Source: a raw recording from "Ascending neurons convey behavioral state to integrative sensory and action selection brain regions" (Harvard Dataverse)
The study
The authors screened ascending neurons, which project from the fly's ventral nerve cord to the brain, recording their axons by two-photon microscopy while tethered flies behaved spontaneously or after puffs.

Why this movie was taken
It is one of 50 driver-line videos, collected to relate the activity of different ascending neurons to behaviour; lines are not controls for each other. An adult female Drosophila (R30A08-Gal4 > OpGCaMP6f, tdTomato) stands on a spherical treadmill. Top: side camera, fly facing right, scale unknown. Bottom: simultaneous cross-section of axons in the neck connective; cyan is OpGCaMP6f (calcium), red is tdTomato (activity-independent), whitish is both. White outlines and magenta numbers (0, 1) are burned-in axon ROI marks and can hide part of an axon. About 0.19 µm/pixel horizontally. 300 frames at 30 frames/s, 0 to 9.97 s (seconds 18-28 of a 150 s video); the two-photon image updates only about 2.3 times/s. CO2 puff from in front at 2.0-2.5 s (±0.2 s). The panel is noisy and compressed, not dF/F, so small calcium changes may be invisible; black or warped margins are probably padding or motion correction.

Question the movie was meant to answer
How, if at all, does fluorescence in these axons relate to the fly's behaviour or to the puff?

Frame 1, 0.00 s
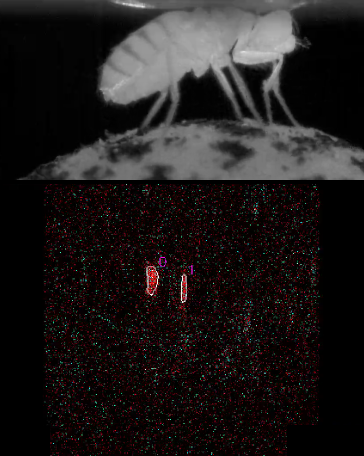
Ascending neurons carry reports from the ventral nerve cord, where leg and body movements are patterned and sensed, up to the brain. Their axons run through the neck connective, here cut in cross-section, so the two outlined profiles (0 and 1) are cables in transit rather than cell bodies or synapses. They are possibly a left-right pair, though one section cannot prove it. When such a neuron fires, calcium enters through voltage-gated channels and OpGCaMP6f brightens within a fraction of a second, then decays more slowly; tdTomato marks the axon whether or not it is active and helps expose movement of the tissue. The experiment asks whether these axons' calcium follows walking, grooming, rest or other actions, or the CO2 puff due at about 2 s, which could act through smell, airflow or the movement it provokes.

At this moment the fly is supporting itself on the ball, with its visible legs extended down to the surface and no obvious grooming posture, consistent with standing, although one frame cannot exclude slow stepping. Both axons show tdTomato with little OpGCaMP6f above the scattered noise, so neither is strongly active by this measure. Low-level firing could still be hidden, making this a provisional baseline.

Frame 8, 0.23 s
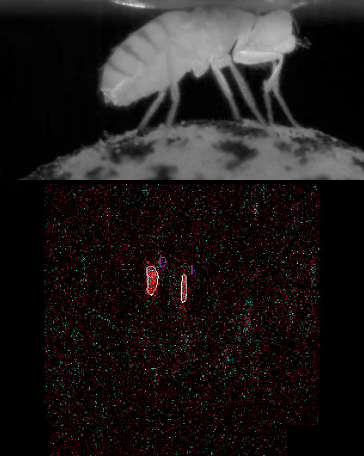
The fly keeps standing, making at most a small postural adjustment. All visible legs stay extended to the ball, with no clear swing of a leg through the air, while the hind and middle legs change angle slightly, the abdomen tip shifts a little and the ball surface rolls marginally toward the head. This fits stance muscles correcting load and balance rather than a walking bout. Such shifts would probably engage leg proprioceptors, which feed circuits in the ventral nerve cord, but whether that reaches these ascending neurons cannot be judged here.

The axon image appears not to have refreshed during this quarter second, so the unchanged tdTomato and low OpGCaMP6f in both profiles are the same measurement repeated, not evidence that the neurons stayed silent through the adjustment. The puff is still well ahead, so this movement is spontaneous with respect to it.

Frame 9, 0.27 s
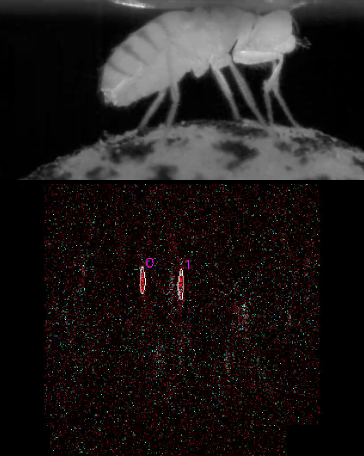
Both ascending axons still look quiet in what is the first fresh calcium sample since the movie began. Profiles 0 and 1 are again filled mostly by tdTomato, with no OpGCaMP6f rise above the scattered noise. This scan may include part of the small postural adjustment, so there is no sign yet that the shift drove strong firing, although weak or brief activity could be missed.

What changed is the connective's geometry. Axon 0's profile is about half as wide, and the two axons lie roughly 1 µm farther apart (about 7 rather than 6 µm). An axon would not remodel this way within one imaging interval, and tdTomato, which ignores calcium, shows the same change. The soft neck tissue was therefore probably displaced or deformed. In earlier work of this kind such sections were swept through depth with a piezo-driven objective (PMC6197219), so tissue moving while a scan is being built could also reshape a profile, with residual motion correction and redrawn outlines contributing. The fly's stance is unchanged between these two frames.

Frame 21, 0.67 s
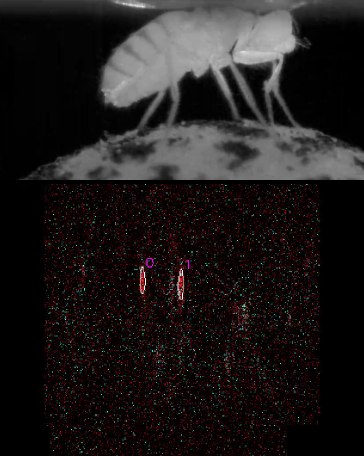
The fly has settled into quiet standing. Its feet keep their places on the ball, no leg swings, and the ball barely turns, so the small postural adjustment seen earlier did not grow into walking or grooming. Standing still is not motor silence: in insects, slow motor neurons keep leg muscles under tension while proprioceptors report joint angle and load, and that loop probably holds this posture, although neither part is recorded here.

The ascending axons cannot yet be matched to this stillness. Both profiles, with their tdTomato, low OpGCaMP6f and surrounding speckle, are the same scan held since 0.27 s, so they add no second measurement of low calcium and do not show whether the tissue displacement persisted. Whether that scan was recorded just before it appeared or while it was held is not known, so it may already sample some undisturbed standing.

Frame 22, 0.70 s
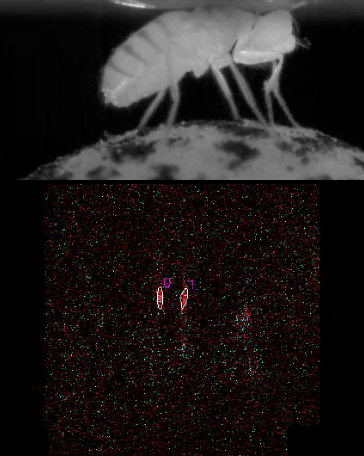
Both ascending axons remain quiet by this measure while the fly stands still, in a fresh scan that follows about half a second of settled standing. Profiles 0 and 1 are still dominated by tdTomato, and the few OpGCaMP6f-bright pixels in them give no sign of a rise over the earlier scans. Quiet standing therefore comes with no obvious strong calcium rise, though weak tonic firing could be missed.

The connective itself has not been still. The two axons now lie about 4.6 µm apart, down from about 7.3 µm and closer than at the start, and both profiles are shorter, with axon 1 tilted. Because their spacing changed, this is not a simple sideways slide. The tissue was probably deformed, or moved while the scan was being built, perhaps by internal or neck movements hidden from the side camera, with uneven motion correction as an alternative. Since the legs kept their places, visible stepping is not needed for such shifts, and this scan is not a clean resting reference.

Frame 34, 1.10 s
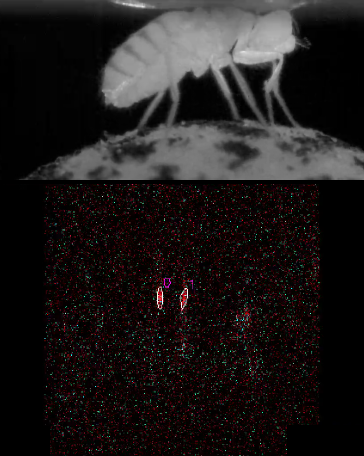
The fly goes on standing quietly. Every visible foot keeps its place and the ball hardly turns, apart from a barely detectable shift of the abdomen tip. The leg muscles are therefore holding a stable posture, with no stepping, grooming or preparation for either that the side camera can show.

The ascending axons have not been measured again: the same scan has been held since 0.70 s, down to its speckle, so their low OpGCaMP6f is not new evidence of silence. The uninterrupted stillness does improve what the next scan can tell us. GCaMP6f signals in fly neurons typically fade over several hundred milliseconds, so any weak calcium left from the postural adjustment in the first quarter second should by then have largely declined. A rise in that scan would point to activity during standing itself, still before the puff, provided tdTomato does not rise with it as it might if the tissue moved.

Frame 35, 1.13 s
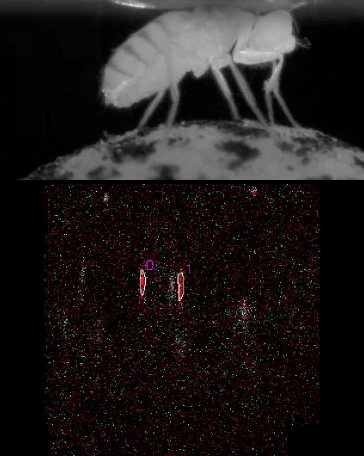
Both ascending axons remain quiet in this fresh scan, which follows several hundred milliseconds of stillness. Profiles 0 and 1 are still filled mainly by tdTomato, with no clear OpGCaMP6f rise inside either outline. Standing before the puff therefore still comes without obvious strong firing, although weak tonic activity would be hard to detect.

The connective has largely reversed its earlier distortion: the axons are about 7.2 µm apart again, both profiles have lengthened, and axon 1 has lost its tilt. That reversal fits soft tissue springing back, perhaps driven by internal or neck movement, since the legs kept their places; uneven motion correction could contribute. A faint patch carrying OpGCaMP6f as well as tdTomato is again visible beside axon 1, on the side facing axon 0. A fainter version was there at 0.27 s, when the axons had this same spacing, and was weaker at 0.70 s, when they were closer. Because it comes and goes with the tissue's position, it is probably another labelled process carried in and out of the section, as are the small double-labelled spots farther out, so these cannot be read as calcium responses of the two axons.

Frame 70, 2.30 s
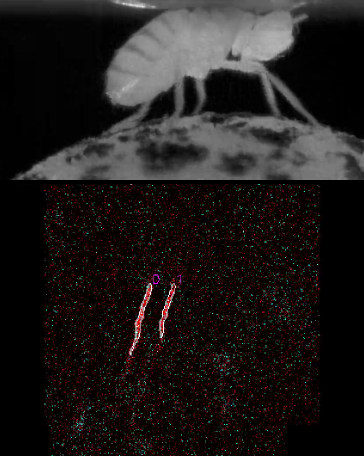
The puff reaches the fly's antennae and the fly retreats. At 1.97 s the feathery aristae, which had projected ahead of the face, are swept back against it while the legs have not yet moved. The ball begins to roll toward the head, opposite to forward walking, by 2.00 to 2.07 s, a foreleg reaches ahead of the head at 2.07 s, and by 2.30 s the legs are re-placed, with hind legs stretched back and forelegs forward. Bending the aristae excites wind-sensitive neurons of Johnston's organ (PMC4023023), and CO2 puffs at the antennae drive deflection-sensitive descending neurons in tethered flies (PMC9605690). So rapid air-movement signals, alone or with CO2 smell, probably recruited the command to back away. The delay of 0.1 s or less makes coincidence unlikely, though this is one trial.

The ascending axons are still quiet in the resting scan at 1.57 s. The next scan, on view from 2.00 s through 2.30 s, shows both tdTomato-filled profiles tilted and roughly doubled in length, with their spacing narrowed to about 4.8 µm. That stretch is already present as the ball starts to move, after long stillness, so each scan is probably recorded roughly over the time it is held, and the connective was shifting as it was built. Axon 0 has somewhat more OpGCaMP6f than at rest, but its tdTomato is brighter too, so a small calcium rise cannot be told from displacement.

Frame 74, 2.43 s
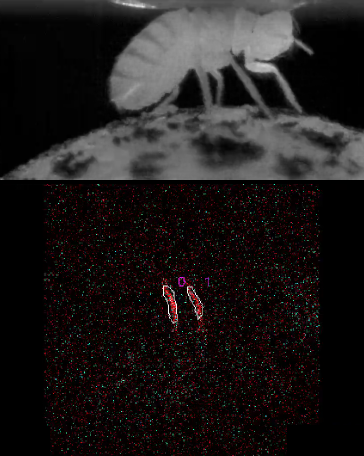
The fly's backward retreat ends and begins to reverse while air is still striking it, since the aristae remain swept back against the face. The ball rolls toward the head quickly until about 2.33 s, slows, and by 2.43 s has started to turn the other way. Meanwhile the legs reposition: one foreleg leaves the ball and is extended in the air ahead of the head, as expected of a leg entering swing, while the other legs in view support the body. Motor circuits in the ventral nerve cord have probably switched from driving stance legs backward to arresting that motion.

The scan that appears at 2.43 s shows both ascending axons dominated by tdTomato, with OpGCaMP6f no higher than in the resting scans relative to tdTomato. It could have been recorded just before it appeared or while it is held, so it may sample the retreat, the reversal or both. A strong, lasting response to the puff is therefore less likely, though weak or delayed activity remains possible. Both profiles have shortened (axon 0 by nearly half) and reversed their tilt, while staying about 4.7 µm apart. The connective is probably still being displaced, or incompletely corrected.

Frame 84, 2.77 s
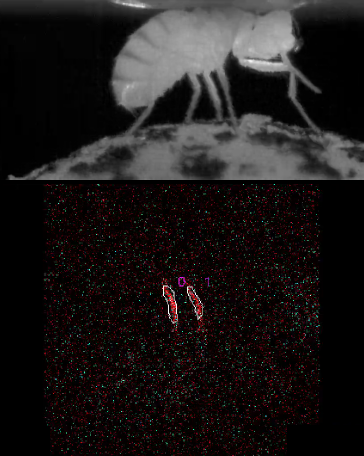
The fly does not settle after braking: it goes straight into rapid forward stepping. Legs swing and land repeatedly, a foreleg reaches ahead of the head and touches down while another is raised, and the middle feet regroup from spread to close together by 2.77 s. The ball rolls quickly toward the abdomen from about 2.47 s, slows to a near-stop by 2.60 s, jerks briefly toward the head at about 2.63 s, then rolls quickly toward the abdomen again. The ventral nerve cord has probably shifted from retreat to a forward stepping pattern, with one brief backward correction. The aristae begin to spring forward again at about 2.53 s, so the air stream ends only then. Forward rolling began up to 0.1 s earlier, so the end of the puff cannot have triggered the switch.

Both ascending axons show the scan that appeared at 2.43 s. If scans are recorded while they are held, as the stretch at the retreat's onset suggested, its low OpGCaMP6f covers part of this stepping; otherwise the stepping is still unsampled.

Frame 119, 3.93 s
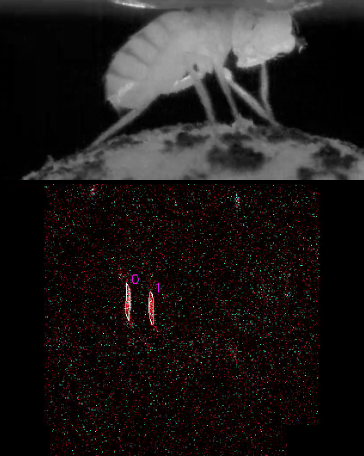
The fly sustains rapid forward walking after the puff, then pauses and turns. Forelegs repeatedly reach ahead and land, and middle legs alternately bunch and spread, as the ball rolls quickly toward the abdomen until about 3.67 s, apart from a momentary stop near 3.33 s. The ball then nearly stalls. From 3.90 s its nearer surface swings back toward the head while a bump at the crest hardly moves, as expected if the fly turns toward the side facing the camera rather than walking. Ventral nerve cord circuits are probably alternating swing and stance, with leg proprioceptors timing the transitions, then making the two sides unequal to steer.

Three fresh scans appear during this stretch, and both ascending axons stay dominated by tdTomato. In the last, held through 3.93 s, axon 0 carries more OpGCaMP6f relative to tdTomato than in any scan before the puff. This is weak evidence of a calcium rise, because the profile is narrow and its outline adds pale pixels, and the preceding scan shows little increase. A large, steady response to forward walking is therefore unlikely. A process carrying both labels appears briefly away from the pair; its transience, alongside axon 0 shortening, then elongating and straightening, fits tissue moving through the section rather than firing.

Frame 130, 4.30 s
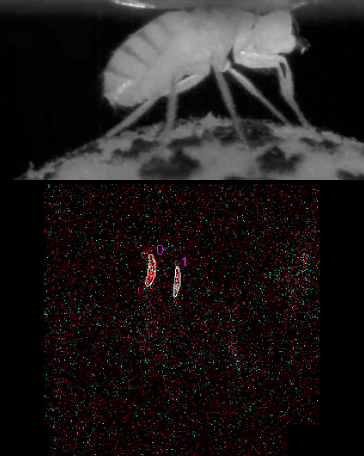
The fly finishes its turn and walks forward again, unevenly. The nearer ball surface swings toward the head until about 4.03 s, then creeps toward the abdomen. One foreleg reaches ahead and lands, and both are down around 4.13 s as the ball nearly stalls. The ball then rolls quickly toward the abdomen while a foreleg swings out again and a middle leg sweeps back in stance. The nearer ball surface travels farther than the bump at its crest, so the stroke probably includes a turn the other way. Probably the ventral nerve cord is adjusting stance force and direction from step to step.

The one fresh scan shows the two axons differently. Axon 1 is paler than in any earlier scan, with roughly twice as much OpGCaMP6f relative to tdTomato as at rest, and its tdTomato has not brightened with it. Axon 0 rises less. This is the clearest hint so far of calcium entering an axon, though one narrow profile in one noisy scan cannot settle it or tie it to the turn. The axons moved together, about 4 to 5 µm sideways, with similar spacing, and a faint distant double-labelled patch is also in view. That suggests the connective shifted largely as a block, with axon 0's new bend showing local distortion.

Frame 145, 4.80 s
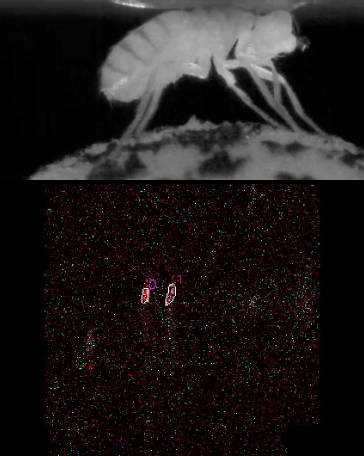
The fly finishes a forward stroke, then its movement reverses, probably into a brief step back or a recoil as it brakes. Through about 4.63 s the ball rolls toward the abdomen while a foreleg swings out and lands and a middle leg swings forward from under the body. From 4.67 s to 4.80 s the crest bump and nearer dark patches move back together toward the head. A foreleg also projects briefly ahead of the head. Coming more than 2 s after the puff, this reversal is more likely spontaneous or a stepping adjustment than a direct CO2 response.

The single fresh scan appears just as the stroke turns into the reversal, so it may sample either. Axon 1 still carries more OpGCaMP6f relative to tdTomato than at rest, though less than at 4.20 s, and axon 0 is also slightly raised; both profiles are small, so this is a weak hint of calcium rather than a clear response to either movement. Axon 0's profile is about half as long, both axons have moved at nearly constant spacing, and double-labelled patches appear elsewhere, which fits the connective shifting through the section.

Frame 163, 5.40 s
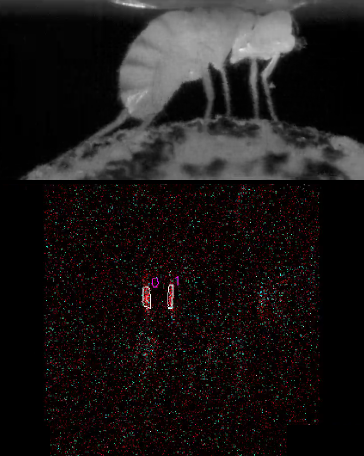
The fly recovers from the brief reversal into another forward stroke, then brakes while curling its abdomen down. A foreleg repeatedly reaches ahead of the head, and from about 4.9 to 5.1 s the ball rolls toward the abdomen. It then slows, with its nearer surface drifting slightly back toward the head, and is nearly still by 5.37 s. The middle and front legs now stand almost upright, the hind legs trail behind, and the abdomen tip comes close to the ball. Abdominal ventral muscles are probably contracting; this could be bracing, abdominal movement or the start of another action, and one bend cannot decide.

The one fresh scan, arriving at about 5.07 s, falls near the restart and the early curl. Both ascending axons remain mostly tdTomato. OpGCaMP6f stands a little above the resting scans in both outlines, but the excess lies mostly at the outlined margins, so no event here is strongly reported. Axon 0 has lengthened and axon 1 straightened at similar spacing, while faint double-labelled patches have shifted, which again fits tissue movement.

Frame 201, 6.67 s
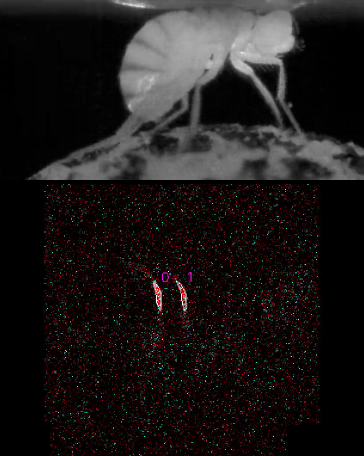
The fly first slips backward or turns, then holds a braced posture with its abdomen bent to the ball, then repositions its forelegs. From 5.40 to 5.53 s the ball's nearer surface rolls fast toward the head, by more than half a body length; a hind leg then swings high behind the abdomen and the ball rolls back toward the abdomen until about 5.8 s. From about 5.84 to 6.24 s the feet stay almost in place and the ball only rocks slightly, so stepping circuits have probably yielded to postural support. The abdomen is most strongly bent here, its underside at or almost at the ball. A hind leg lifts at about 6.27 s and the abdomen rises; by 6.40 s both forelegs are off the ball, one raised to head height. One reaches ahead again, and by 6.67 s both are down in front.

Three fresh scans cover this. Axon 0 carries more OpGCaMP6f relative to tdTomato than it did before the puff in the first and last, less so in the middle one, where its tdTomato also dims as both axons shift unequally; axon 1 is raised mainly in the last. The rises are modest and the profiles narrow, so they suggest weak calcium without matching one posture. The axons return bent, with a faint tdTomato-rich strand beside axon 0, which fits temporary deformation of the connective.

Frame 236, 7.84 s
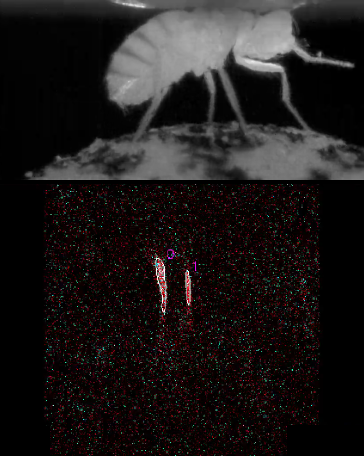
The fly breaks its braced pause with alternating forward and backward movements. A hind leg lifts behind the body at about 6.9 s. By 7.07 s, as the ball rolls briefly toward the abdomen, the forelegs converge and the middle legs bunch, a pose held to 7.27 s. The forelegs reach down to the ball without visible rubbing, so overlapping stance legs are likelier than grooming. A hind leg lifts again at about 7.4 s. The ball rolls toward the head in two pulses, at 7.30 to 7.40 s and 7.53 to 7.70 s, while the hind legs come forward under the body, as expected if the fly steps back or turns. It then rolls toward the abdomen again as a foreleg reaches ahead of the head and the abdomen straightens rearward. Leg and abdominal circuits are probably shifting load before forward stepping resumes.

Across three fresh scans axon 0 becomes paler: in the last two it holds roughly twice as much OpGCaMP6f relative to tdTomato as before the puff, including well inside its outline. Axon 1 rises less and less consistently. Axon 0's profile also nearly doubles in length, so displacement contributes, but tdTomato does not rise in proportion, and a modest calcium increase is therefore likely. The tdTomato-rich strand beside it disappears, which again supports tissue displacement.

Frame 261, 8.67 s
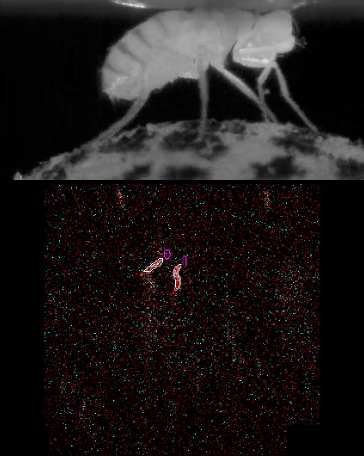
The fly turns its stop-and-start repositioning into renewed forward stepping. The reaching foreleg lands by 7.97 s, and the ball then barely moves until about 8.25 s, although a foreleg is reaching ahead again by 8.10 s. The middle legs come forward, and at 8.40 s both forelegs appear clear of the ball while the legs behind them carry the body. One foreleg is down by 8.54 s and both by 8.67 s, so these are more likely overlapping swings than grooming. From 8.30 s the ball's dark patches move toward the abdomen, quickly and then slowly, as expected if stance legs push backward and then brake.

Two fresh scans fall in this restart. Axon 0's extra OpGCaMP6f persists in both, even though its profile is now short and its tdTomato has not brightened, which makes the longer profile at 7.84 s a less likely explanation; axon 1 is raised less. The change is still modest and the profiles small, so it suggests continuing weak calcium rather than a burst tied to one step. Both profiles shorten and tilt sharply, then axon 0 lengthens and axon 1 becomes upright and bent. Two widely separated double-labelled patches appear together in the second scan, probably other processes carried into the section as the connective moves, rather than newly active axons.

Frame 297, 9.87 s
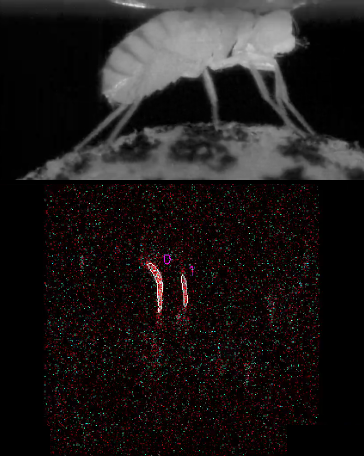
The fly ends its stepping bout with what looks like a short backward adjustment, then returns to quiet standing. The ball rolls on toward the abdomen until about 8.9 s, with both middle legs forward at 8.87 s, and at 9.07 to 9.10 s a foreleg is held in the air ahead of the head. Meanwhile the ball's dark patches move toward the head, slow by 9.27 s and then stop. The foreleg lands closer in, as expected if it steps back, and the feet keep their places through 9.87 s. Coming over 6 s after the puff, this is probably spontaneous braking, with postural circuits replacing the stepping rhythm.

Two fresh scans appear here. At 9.03 s axon 0 has almost exactly the size, shape and tdTomato it had at 0.00 s, yet about half as much OpGCaMP6f again, so for once the comparison is not confounded by profile shape. Axon 0 stays raised in the 9.47 s scan while the fly stands still; axon 1 has changed little from rest. This could be calcium outlasting the stepping, slow arousal, or a slow drift in the signal, and it is not locked to one action. Axon 0 broadens, then becomes long and bent, while their spacing widens and narrows again, consistent with a displaced connective.

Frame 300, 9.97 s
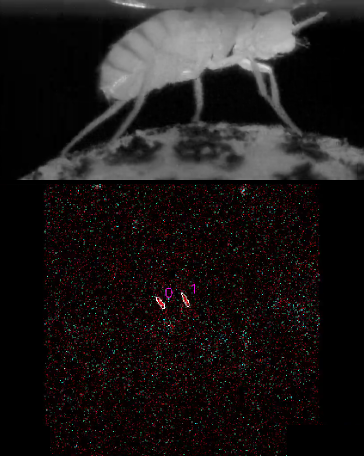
The fly breaks its short pause by raising a foreleg, probably starting a step or high reach. One foreleg lifts clear by 9.94 s and is stretched forward to head height by 9.97 s, while the remaining stance feet shift toward the abdomen. Ventral nerve cord circuits are probably coupling this swing to a redistribution of load among the supporting legs, but the ball markings barely move, so a walking direction is not established. The leg does not visibly touch the head, giving no sign of grooming.

The scan that appears at 9.90 s arrives as the lift begins, and its sudden distortion after about half a second of stillness suggests that it was recorded during the lift, as the stretched scan at 2.00 s seems to have been during the retreat. Both ascending axons are again dominated by tdTomato, with axon 0's earlier extra OpGCaMP6f no longer evident, but the profiles are so short and narrow that this comparison is weak. They tilt at similar spacing, and labelled patches appear far from them, one rich in OpGCaMP6f; connective displacement is likelier than firing, though activity elsewhere is not excluded. The excerpt ends with a modest, slow change in axon 0 and no sharp response tied to the puff or to one behaviour.

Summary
Ascending neurons carry information from the ventral nerve cord, which patterns and senses body movement, to the brain. If these two axons fired strongly, OpGCaMP6f should brighten without a matching rise in tdTomato. The fly stood quietly, with only a small early postural adjustment, until air swept its aristae back at 1.97 s. Within about 0.1 s it retreated, then reversed into forward stepping at about 2.45 s, before the aristae began to recover at about 2.53 s. Forward walking continued to about 3.7 s, followed by a turn, uneven steps, a brief reversal near 4.7 s and a faster slip back or turn at 5.4 s. It then braced with its abdomen bent to the ball until about 6.2 s. Alternating forward and backward movements from 6.9 s led to forward stepping at 8.3 s, a backward adjustment near 9.1 s, and standing until a foreleg rose at about 9.9 s. Both axons stayed dominated by tdTomato, but axon 0 held more OpGCaMP6f later than before the puff. Their profiles repeatedly shifted, tilted and changed length, most likely because the connective moved while it was scanned.

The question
The movie answers partly. I saw no sharp response of either axon locked to the puff, retreat, forward stepping or standing. Relative to tdTomato, though, axon 0's OpGCaMP6f was low in all five scans before the puff, mixed after movement began, and roughly doubled on average from 7.3 to 9.5 s, including a scan during quiet standing. At 9.03 s its profile matched that at 0.00 s in size and tdTomato, yet held about half as much OpGCaMP6f again. Axon 1 changed less, with a possible brief doubling at 4.20 s. This fits weak calcium entry linked to movement or arousal, but burned-in outlines, tissue movement, a slow drift and display contrast remain alternatives, and one puff in one fly cannot separate puff from movement. The dF/F traces from the full recording are needed.

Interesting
1. The connective deforms even while the legs stand still (0.27 to 1.13 s): axon spacing falls from about 7.3 to 4.6 µm and recovers. Hidden neck, gut or body-wall movement could drive this. I am confident of the displacement, unsure of its source; motion correction could contribute. Raw tdTomato volumes with cameras on the neck and proboscis would test it.

2. The abdomen bends down during braking, most strongly at about 5.8 to 6.2 s, when it comes to or almost to the ball, and is straighter at 0.00 and 9.97 s. Arousal or bracing could recruit abdominal muscles. I am fairly sure of the posture, not its cause, since body pitch and legs confound it. Tracking abdominal angle across CO2, plain-air and unpuffed bouts would help.

3. The fly switches from retreat to forward walking while the air stream is still holding its aristae back, so the end of the puff is not the trigger. Rapid adaptation, or a fixed short retreat, might explain it. The order is clear here, but this is one trial. Varying puff duration, with ball tracking, would show whether the retreat keeps a fixed length.

